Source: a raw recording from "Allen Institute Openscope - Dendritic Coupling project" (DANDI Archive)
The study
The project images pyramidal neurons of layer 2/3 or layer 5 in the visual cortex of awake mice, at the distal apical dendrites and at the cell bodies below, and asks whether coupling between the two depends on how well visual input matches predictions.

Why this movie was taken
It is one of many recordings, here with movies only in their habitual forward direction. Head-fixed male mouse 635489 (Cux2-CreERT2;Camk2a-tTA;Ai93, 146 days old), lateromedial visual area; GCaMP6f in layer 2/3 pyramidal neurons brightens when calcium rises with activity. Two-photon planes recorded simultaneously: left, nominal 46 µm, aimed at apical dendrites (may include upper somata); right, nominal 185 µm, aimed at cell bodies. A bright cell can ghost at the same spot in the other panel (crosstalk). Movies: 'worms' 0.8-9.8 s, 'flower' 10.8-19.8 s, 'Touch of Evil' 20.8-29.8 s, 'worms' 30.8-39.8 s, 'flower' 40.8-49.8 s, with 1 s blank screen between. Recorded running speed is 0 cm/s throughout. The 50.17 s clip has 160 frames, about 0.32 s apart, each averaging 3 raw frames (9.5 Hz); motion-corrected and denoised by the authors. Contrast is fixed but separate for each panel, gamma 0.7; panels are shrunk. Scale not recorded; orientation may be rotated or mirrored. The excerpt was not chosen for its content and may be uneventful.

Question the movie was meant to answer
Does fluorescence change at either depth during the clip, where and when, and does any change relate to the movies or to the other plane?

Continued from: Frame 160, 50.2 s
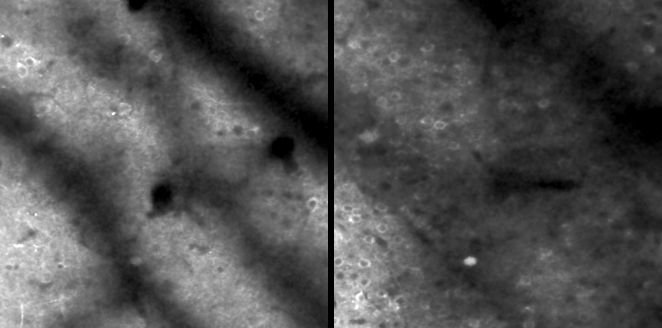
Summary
Layer 2/3 pyramidal neurons combine inputs near the soma with inputs on apical tufts. Spikes and dendritic events admit calcium, GCaMP6f brightens, then clearance and unbinding dim it. Here activity passed among scattered cells in brief bursts while most neighbours stayed quiet. Two deep somata rose near 0.6-0.9 s, and a third climbed from 1.6 to 2.5 s with its surrounding dendrites, which dimmed first. Other deep somata surged at 5.4, 8.5, 10.7, 13.6, 21.1, 26.8, 33.4, 38.5, 41.0 and 42.9 s. Upper somata fired hard at 7.3, 13.3, 27.8 and 47.3 s, without matching bright deep cells.

Shallow dendrites took in calcium at 4.4 s (fading by 5.7 s), about 22.1-23.0 s, and 32.2-33.8 s; the last two were the same branch. Other short segments lit at 12.9 s. Beneath this, broad neuropil rose and fell by several per cent at both depths together, lowest at 14.5-14.8 s and highest at 38.5-38.8 s, when several deep cells fired in a loose relay. Quiet phases mean no large transients, not silence. The mouse was stationary throughout, so running does not explain the changes.

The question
Partly. Fluorescence clearly changed at both depths: deep somata at 8.5, 10.7 and 33.8 s, upper somata at 7.3 and 27.8 s, and shallow branches at 4.4, 22.1 and 33.8 s. A relation to the movies was not shown. Several deep rises (0.6-0.9, 10.7, 20.8-21.1 and 40.7 s) lay close to onsets, in frames too coarse to order securely, and no cell repeated reliably: the low-patch somata late in the two 'flowers' were different cells. Neuropil swings did not match between the two showings of 'worms', and for 'flower' matched no better than between different films.

The planes were related in one way: their neuropil brightness moved together (correlation about 0.95). A recording of the same mouse with a blank screen and Gabor patches shows the same (about 0.92), so this does not depend on these films. Earlier work found layer 2/3 neuropil fluctuations coherent across at least 200 µm within a plane [PMC5519560]. Crosstalk, a small depth movement or other shared optical change may contribute. Coupling between one cell's tuft and soma was not established. The best candidate is 12.9 s, when a shallow segment and a deep soma almost beneath it brightened in the same frame, but the soma's larger burst at 13.6 s left the segment dim. Shallow spots matching bright deep somata (10.7 and 42.9 s) are probably crosstalk.

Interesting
First, the same shallow branch, near the upper somata, brightened at 22-23 s and 32-34 s, in two different films and each time one to two seconds after onset, without a matching deep soma during its main events. Its first event came while neuropil was low, so it was local: a dendritic spike, or back-propagation from a parent outside the plane. I am confident of the recurrence, not its origin, and no such event followed the other onsets. Sparse labelling, tracing the branch to its soma, and faster paired imaging would decide.

Second, the same upper soma, across the large vessel, burst near 7, 28 and 47 s, during three different films. The roughly 20 s spacing could reflect slow excitability or state fluctuations, or chance; three events make rhythm very uncertain. Longer recordings with a grey screen and pupil tracking would test this, and also whether arousal moves the shared neuropil signal.

Third, the nuclear-filled soma stayed bright but was not silent: it flashed by about a quarter to a third at 3.5, 36.9 and 38.2 s. It may overexpress indicator or be unhealthy, with a high resting signal that masks small events, yet it still produces calcium transients. Nuclear filling is fairly clear; its cause is not. Targeted electrical recording, repeat imaging over weeks, and later staining for indicator level and stress markers could distinguish these.

